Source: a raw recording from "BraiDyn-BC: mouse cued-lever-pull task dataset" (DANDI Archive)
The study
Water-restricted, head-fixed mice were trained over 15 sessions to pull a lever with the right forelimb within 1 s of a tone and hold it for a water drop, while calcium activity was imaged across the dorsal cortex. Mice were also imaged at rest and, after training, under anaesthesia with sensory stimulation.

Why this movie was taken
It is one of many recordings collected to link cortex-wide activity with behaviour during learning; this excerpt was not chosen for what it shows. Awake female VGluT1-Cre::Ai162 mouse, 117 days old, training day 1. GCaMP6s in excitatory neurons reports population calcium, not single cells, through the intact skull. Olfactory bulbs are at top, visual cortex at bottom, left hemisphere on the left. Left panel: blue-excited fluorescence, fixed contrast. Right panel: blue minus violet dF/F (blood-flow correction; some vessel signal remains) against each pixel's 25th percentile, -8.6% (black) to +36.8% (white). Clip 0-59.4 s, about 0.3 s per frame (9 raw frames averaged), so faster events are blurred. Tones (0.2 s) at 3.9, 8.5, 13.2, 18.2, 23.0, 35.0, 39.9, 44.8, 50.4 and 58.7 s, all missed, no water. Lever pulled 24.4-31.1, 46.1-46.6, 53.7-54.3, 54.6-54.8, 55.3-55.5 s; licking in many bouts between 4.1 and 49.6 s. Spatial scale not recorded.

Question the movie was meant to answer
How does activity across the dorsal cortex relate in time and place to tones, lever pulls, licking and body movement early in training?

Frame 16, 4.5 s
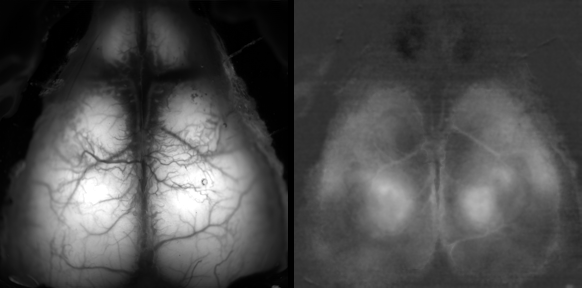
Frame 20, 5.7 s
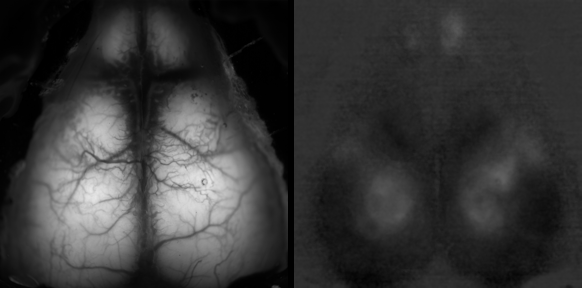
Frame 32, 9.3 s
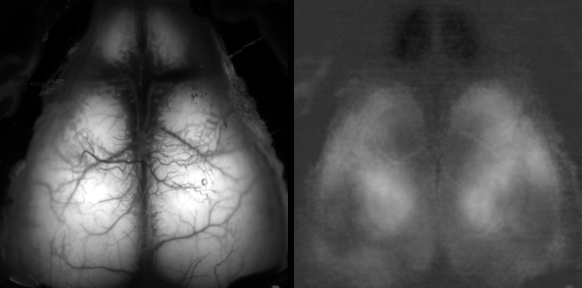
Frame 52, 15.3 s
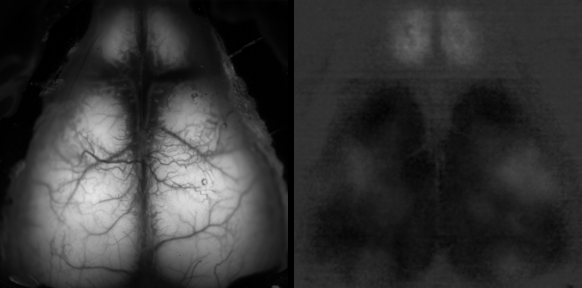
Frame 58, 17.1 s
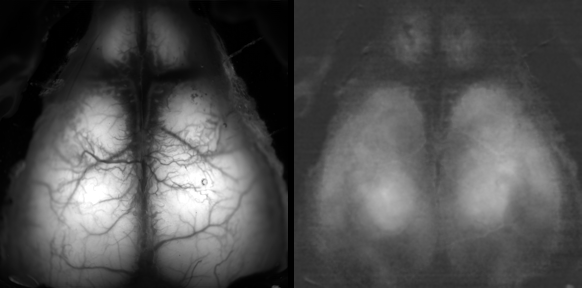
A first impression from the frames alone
A medial frontal and lateral pair flips sign as a unit: raised in quiet states, lowest inside movement bursts. Seen: at 42.3-44.1 s, and weakly at 52.5 s on the right, a round medial frontal spot and a lateral zone are raised while limb and trunk cortex is low. At 18.6 s both are raised strongly. At 47.4 s, and again at 54.3-55.8 s, what look like the same medial frontal spot and lateral zone are the darkest parts of otherwise bright hemispheres. The close-ups place the frontal spot in nearly the same position in both signs, and it is also a dark island at 4.5, 4.8 and 9.3 s. The earlier notes treat the rises and dips separately. Inference: whisker motor and barrel cortex may form one module that competes with the limb, trunk and orofacial maps, so the cortex moves along a whisker-versus-body axis. Established: these two areas are strongly and reciprocally connected. The novelty would be the coordinated sign reversal with behavioural state.

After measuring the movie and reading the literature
Frontal and side cortex patches fluctuate together
In all six one-minute clips from four mice a patch in the medial frontal cortex and a patch at the side of the brain share activity of their own, but a drop in this pair's share of activity during movement, beyond simply responding less strongly, was shown in only two of the six clips.

Three tests the claim needs could not be run: whisking scored on face video, a whisker map, and the violet channel. One came out against it: in the main clip the pair, corrected for the hemisphere mean, does not follow body movement (rho -0.14).

What holds is the partnership. A patch in medial frontal cortex and one at the side of each hemisphere, about where barrel cortex should lie, share fluctuations in 6 of 6 clips from 4 mice once limb, orofacial, visual and retrosplenial signals are removed (0.46-0.85), and in 5 of 6 with the hemisphere mean removed. In the main clip both stand above limb cortex while she is nearly still (42-44 s) and are dark islands in two bursts (47 and 54-56 s). The frontal island keeps its place in both signs; the lateral one shifts forward.

'Flips sign' is too strong. At 47.4 s both are about 8% above baseline while limb cortex reaches 32%; only at 48.3 s do they dip just below it. Both rise with movement across the clip. Their largest rise, at 18.6 s, is in a licking bout, and they part company during the long pull. A movement-related global rise with unequal gain explains most of the dark islands.

A relative fall with movement that gain does not explain is shown in 2 of 6 clips: the same mouse at rest (-0.76) and another mouse on day 1 (-0.60). Three show nothing beyond chance shifts and one leans the other way (+0.32). At rest the reversal is visible and raw means fall (frontal 7.8 to 1.5, lateral 8.4 to 3.6%) as limb cortex rises (3.1 to 8.7%), but the raw frontal and lateral correlations do not beat their shift nulls. Competition is not established: raw correlations with limb cortex are positive in 6 of 6, and partial ones negative only in this mouse.

Could processing have made it? Scaling to each pixel's 25th percentile makes low-gain areas look dark beside high-gain ones, and mean regression forces some negative correlation. Nine-frame averaging hides order within 0.3 s, 2 s load bins are coarse, and one minute gives few events. The coupling survives without mean regression, and its mean-regressed form appears in blue alone, though blood absorption is not excluded.

The nearest paper opened, PMC5883328, already reports positive limb and negative barrel correlation with running; barrel-motor coupling is called expected in PMC4909937. The passages read of the source paper report neither. Left as new is the frontal patch sharing the reversal, in two clips, with an incomplete search.

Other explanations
1. Gain difference only: enough for the dark islands and for pair-minus-limb falling with load in task clips, where the mean itself follows load (rho 0.69-0.87). Against it as sole account: coupling left after removing four areas in 6 of 6 clips, and pair above limb at 42-44 s. Sole account about 0.2; contributor near certain.
2. Negative correlation forced by mean regression: raw MF-HL is positive in 6 of 6 clips (0.32-0.85) and raw Lat-HL in 6 of 6. Partial MF-HL without the hemisphere mean is negative in 3 of 6, all the same mouse (-0.49, -0.16, -0.52), and +0.30, +0.33, +0.04 in the other three. Antagonism of the maps as a general rule: about 0.15.
3. Haemodynamic residue: blue-only gives the same structure, but blue also carries absorption and no violet movie is supplied, so the violet test could not be run. About 0.05.
4. Whisking rather than stillness drives the bright pair: cannot be tested, no face video. About 0.45.
5. Lateral zone mixes barrel with a neighbouring area, since bright and dark centres differ: about 0.35.

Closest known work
Nearest opened: PMC5883328 (Shimaoka 2018; passages). Voltage imaging; running correlates positively with limb sensorimotor cortex (17 mice) and negatively with barrel cortex (14 mice). Same: limb-versus-barrel opposition with body movement. Differs: treadmill, voltage, absolute hyperpolarisation; no medial frontal partner in the passages read.
PMC4909937 (Murphy 2016; passages): barrel seeds give 'expected' connectivity to motor areas; limb and barrel seeds give separate motor islands. Same: the module. Differs: no movement-state reversal in the passages.
PMC5328594 (Xiao 2017; passages): barrel neurons' spike-triggered maps follow consensus motifs and projections to motor cortex; no movement contrast.
PMC10120783 (passages): locomotion activation and connectivity, altered M2 connectivity; no paired reversal.
PMC6608481 (Vanni & Murphy 2014): could not be opened, only its title seen in the source's references; probably close for the module.
Left as new: only the frontal patch sharing the reversal with the barrel patch, in 2 of 6 clips.

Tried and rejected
Dark islands as real falls: rejected for the main clip, pair values are about +3 to +13% at 47.1-47.7 and 54.3-55.8 s, below baseline only at 48.3 s. Licking as the switch: mean-regressed pair +0.21 in licking, -0.05 in neither, -0.44 in pulling. Violet subtraction as cause: rejected by blue-only. Drift: negligible. Different frontal places in the two signs: rejected; for the lateral zone only partly. Absolute fall at rest: suggestive only; raw MF rho -0.56 and Lat -0.37 do not pass their shift nulls (-0.59, -0.56), only HL does (0.38 against 0.34). After dropping the first 8 s, MF is -0.42 and Lat -0.28 (p 0.17); some resting movements (52-55 s) raise the pair too. In rec_16131113 bin-to-bin changes go the other way (MF +0.19, Lat +0.43). The shift null on load has only 29 shifts. Tests that could not be run: violet channel, atlas, whisker map, face video. The last two searches were refused, so the literature search is incomplete.

